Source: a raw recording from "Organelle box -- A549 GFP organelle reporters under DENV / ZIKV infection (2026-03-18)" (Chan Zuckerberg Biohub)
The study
Live human A549 lung adenocarcinoma cells, each well carrying one GFP-tagged organelle marker, are imaged in 3D every 6 hours on a spinning-disk confocal, uninfected or after dengue or Zika virus is added. With this marker the archive has 8 dengue fields (well C3), 8 Zika fields (D3) and 5 uninfected fields (B3).

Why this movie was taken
It is one dengue field from well C3, part of a collection for comparing organelles across conditions; it was not chosen for what it shows. Left panel: GFP-tagged VPS35, a marker for retromer/endosomes, as a maximum projection that may not span the whole cell depth, shown with gamma 0.7 and fixed contrast; the brightest parts can saturate. Right panel: label-free phase of the same field, one plane. Scale is 0.353 µm per pixel. There are only 4 frames, at 0, 6, 12 and 18 h after the first; filming began a few hours after virus was added, dose not given. No channel reports which cells are infected. Cells can move, divide or detach unseen between frames. Bleaching, drift and focus are uncorrected, and fields of one well may overlap.

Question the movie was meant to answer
Do the distribution and brightness of VPS35-GFP, and the cells' shape and number, change over 18 h in a well given dengue virus, and if so how?

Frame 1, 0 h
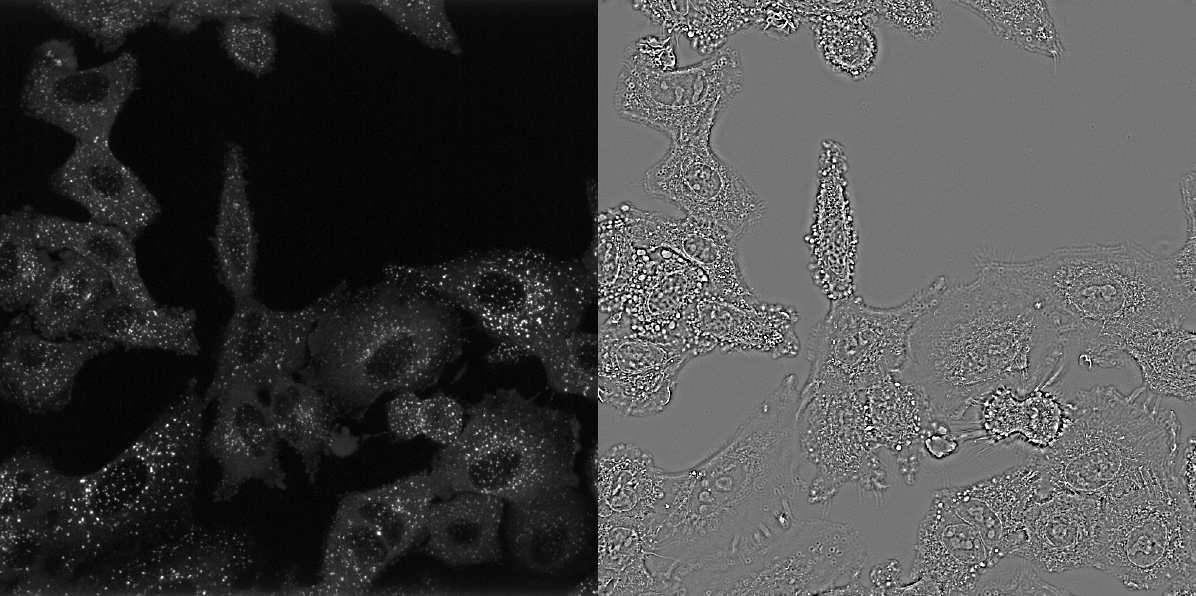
Retromer sits on endosomes in these A549 cells, which are still mostly spread and attached in loose islands separated by bare substrate. VPS35 is the scaffold of the VPS26-VPS35-VPS29 trimer. In other work, RAB7 and SNX3 recruit it from cytosol to endosomes [PMC6031384], where it returns receptors to the Golgi or plasma membrane and spares them from lysosomes. Both pools show here: VPS35-GFP forms discrete puncta over a dim cytosolic haze, and nuclei exclude the haze. Puncta lying over nuclei are probably endosomes above or below them, merged by projection.

Endosomes cluster around many nuclei but also reach the periphery. Cells differ widely: one has large, bright perinuclear puncta while its neighbour has small, faint ones, perhaps from differing expression or endosome load. A rounded, two-lobed pair with puncta in both halves is probably finishing division, so at least some cells are cycling. A small rounded body beside it has diffuse signal without puncta, possibly a bleb or dying fragment. The narrow spindle cell and several cells at the left look coarsely granular in phase; many of the grains bulge past the cell edge and the VPS35 haze fills the bulges, so they are probably surface blebs.

Dengue enters through acidifying endosomes and replicates on ER membranes, so retromer could be perturbed directly or through later stress. Because virus preceded filming and infected cells are unmarked, this is a starting point, not an uninfected baseline.

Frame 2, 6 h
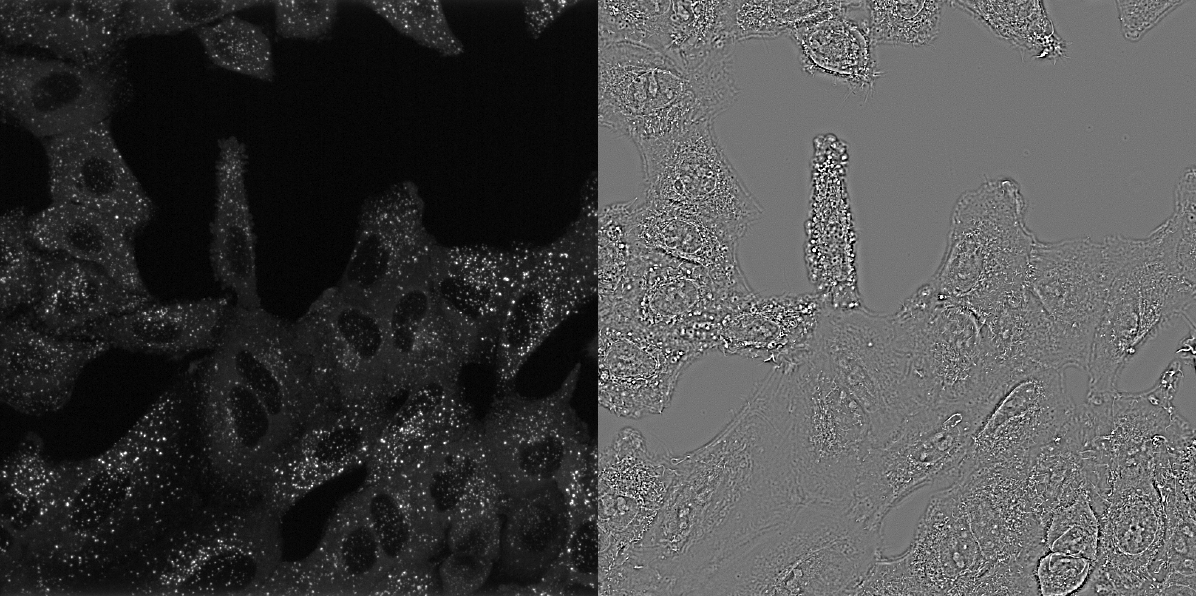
The A549 cells have spread and divided, closing much of the bare substrate between the central islands into a nearly continuous sheet; VPS35-labelled cells now cover about 65% of the field, up from about 53%. The rounded pair is gone. Two flat cells with dense, bright VPS35 puncta now lie close to its position, probably its daughters respread, which supports the earlier reading of late division. At the lower right, two compact, smooth-edged cells press together where one small cell lay, the best sign of a new division here.

Elsewhere migration explains the changes as well as division does. Two bright-punctate cells lie where one stood out, but a similar neighbour was already at its edge. Three flat cells with finer puncta hold the place of one dim cell; two of them, with nuclei about 18 µm apart, each keep their own VPS35 cluster.

Retromer itself shows no clear shift: VPS35 stays on discrete puncta over a cytosolic haze, and the bright-to-dim range among cells persists. Several coarsely granular cells at the left now look flatter and smoother, arguing against a fixed, progressive injury there, although the spindle cell and the pointed cell reaching its base remain beaded. So the well shows growth rather than evident virus-induced damage; infection may be sparse or still early.

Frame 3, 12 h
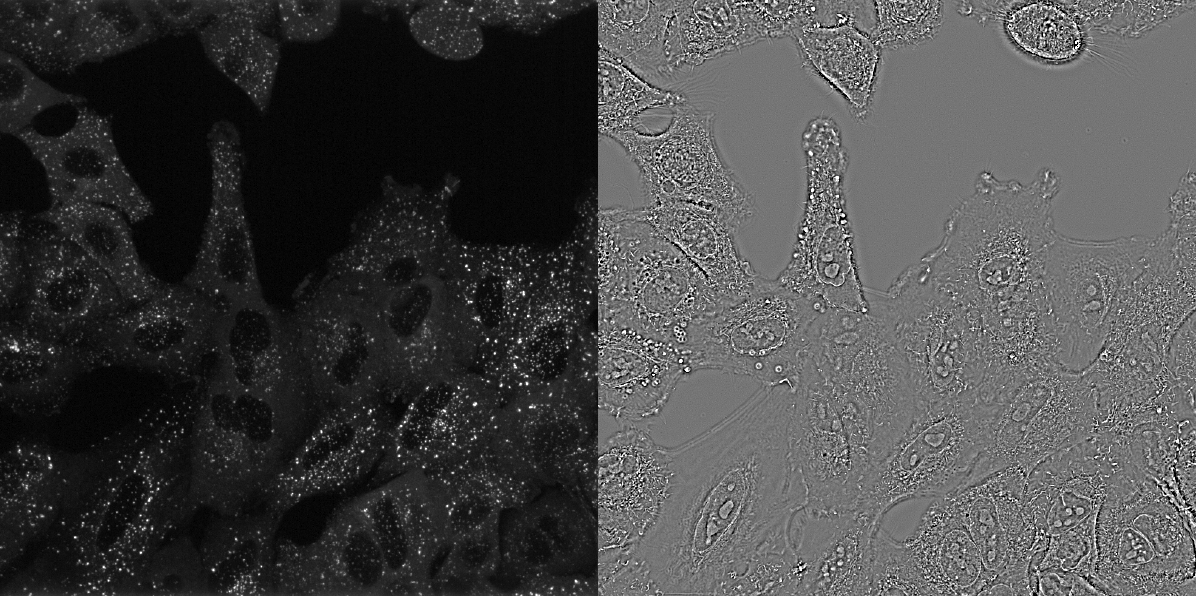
The A549 cells are still migrating and spreading, and they remodel the sheet without evident loss. The two bright-punctate neighbours have moved into the gap beside them, carrying their VPS35 endosomes across a wider area. The lower central gap has narrowed, while neighbours at the upper left have pulled apart, opening holes. The two dim central nuclei now lie about 27 µm apart, up from about 18 µm, and each keeps its own VPS35 cluster, so they most likely belong to separate cells.

At the lower right, a dim cell that had one nucleus now shows two abutting nuclei, so it has probably divided, with or without completing cytokinesis. At the top, a cell has rounded up on radiating retraction fibres, with scattered VPS35 puncta in a fairly even haze and no clear nuclear void. It is probably entering mitosis; early detachment could look similar. The spindle cell has broadened at its base and lost much of its beading, though beads remain along its sides, so this state was also not fixed. Vesicle-rich cells persist at the left.

Retromer remains punctate, with no field-wide loss or collapse toward nuclei. Bright cells stay bright, suggesting stable expression differences rather than a spreading viral effect, but infection remains unmarked.

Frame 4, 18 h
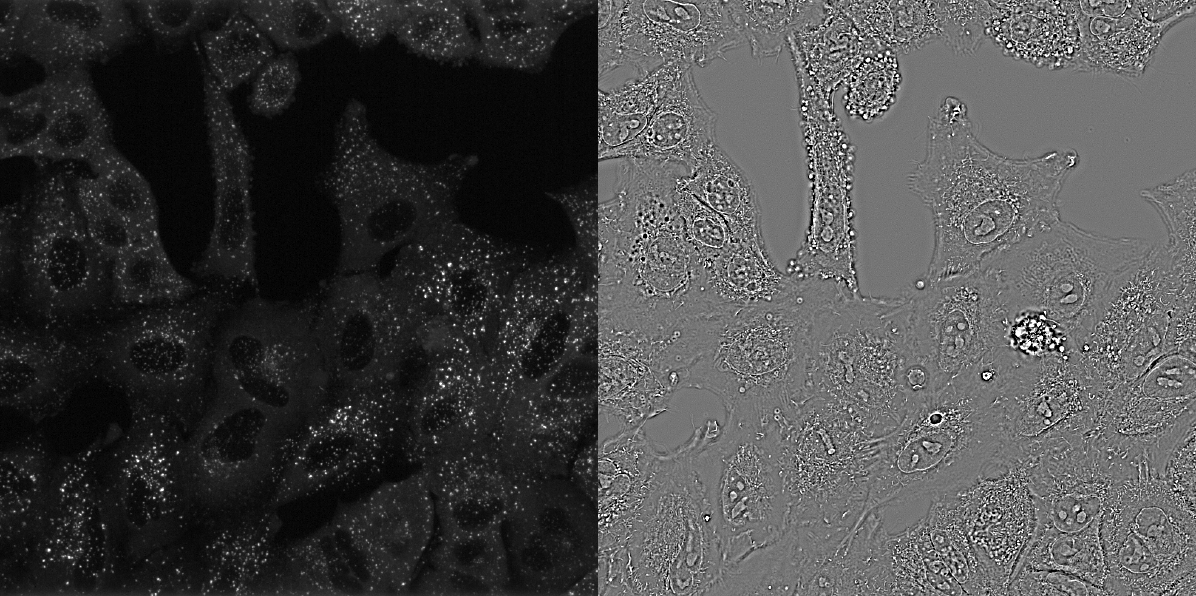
The sheet keeps growing and rearranging, but one A549 cell has probably died. A shrunken, refractile granular body about 17 µm across now lies on the monolayer at the right of centre, with only faint, diffuse VPS35 and no puncta. It fits an apoptotic remnant and lies within about 15 µm of where one of the two separating dim cells had its nucleus; that cell is no longer clearly recognisable, so it may be the one that died, although a drifting remnant is not excluded. Neither dengue nor ordinary turnover can be assigned as the cause.

Two punctate cells with nuclei sit where the top cell had rounded, one flat and one still blebbed, which supports mitosis over detachment. At the upper left, four smaller nuclei occupy the chain where two cells lay, probably two more divisions. The spindle cell has stretched to the upper island and is coarsely beaded again. Beside it, a rounded, blebbed cell with a faint nuclear void could be stressed, retracting or a newly divided daughter.

In another dim cell, left of that pair, two touching nuclear lobes share one VPS35 cluster without a visible boundary, as they did less distinctly before. This could be a binucleate cell or one deeply lobed nucleus.

Some bright cells gather endosomes beside the nucleus, probably as they change shape. Elsewhere VPS35 stays dispersed and punctate. Over 18 h, retromer shows no field-wide redistribution, though sparse infection could be hidden.

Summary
Retromer, built on VPS35, sorts cargo on endosomes and returns receptors to the Golgi or plasma membrane, sparing them from lysosomes. In these A549 cells VPS35-GFP stays on discrete puncta over a cytosolic haze from 0 to 18 h, so retromer remains on endosomes, although its sorting activity is not measured. At 0 h the cells form loose islands, and one rounded pair is probably finishing division. By 6 h spreading and division have joined the central islands into a nearly continuous sheet. Between 6 and 12 h bright-punctate cells spread their endosomes across neighbouring space, while gaps open at the upper left. A cell rounded on retraction fibres at 12 h is replaced by two cells at 18 h, one flat and one blebbed, which supports mitosis; two more divisions are likely at the upper left. By 18 h a shrunken, granular body with little VPS35 lies on the sheet, probably an apoptotic remnant, near where a dim cell was last seen. Some bright cells then hold endosomes tightly beside the nucleus, but most keep them dispersed. Growth and remodelling outweigh visible death.

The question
Partly. VPS35-GFP distribution shows no field-wide change: puncta hold about a tenth of the signal in every frame (9 to 11%), large differences between cells persist, and perinuclear gathering at 18 h is limited to some bright cells. Brightness per covered area drifts down by about 16 to 19%, while the whole-field signal rises slightly as cells fill the field. Three uninfected fields and two other dengue fields also dim, by up to about 17% depending on where the cell edge is set, so flattening or bleaching is likelier than a dengue effect. Cell shape changes clearly: cells flatten and spread, and covered area rises from about 53 to 65, 69 and 75%. The uninfected fields fill in too. Cell number probably rises, given likely divisions in every interval, but migration across the field edge contributes and cells were not fully counted. One probable death appears at 18 h. The movie cannot attribute any of this to dengue: infection is unmarked, filming began after virus was added, the uninfected fields come from one well and lack a usable 6 h frame, and fields of a well are not independent replicates. Sparse infection could be hidden.

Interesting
1. Coarse beading comes and goes. The spindle cell is beaded at 0 and 6 h, smoother at 12 h and beaded again at 18 h, when it is stretched to the upper island. Many beads project past its edge and contain the VPS35 haze, so reversible surface blebbing is likelier than internal vesicles. Similar beaded cells occur in the uninfected well, so it need not be viral. The change is clear, though one phase plane makes focus a concern; the cause is a guess. Minute-scale 3D imaging with a membrane dye would test it.

2. A left-hand cell has round, phase-dark bodies around its nucleus, a few by 12 h and conspicuous at 18 h, without matching large VPS35 structures. They could be lipid droplets, which dengue increased in other cells [PMC2760139], or vacuoles. Identity is uncertain. Lipid and lysosome dyes plus dengue NS3 or envelope staining would decide.

3. Two touching nuclear lobes in a dim central cell share one VPS35 cluster at 18 h, with no visible boundary. Failed cytokinesis or cell fusion could leave a binucleate cell with a shared endosome-organising centre; a single deeply lobed nucleus is the alternative. Confidence is moderate that they lie in one cell and low for the cause. Membrane, centrosome and Golgi labels, with faster imaging, would test it.

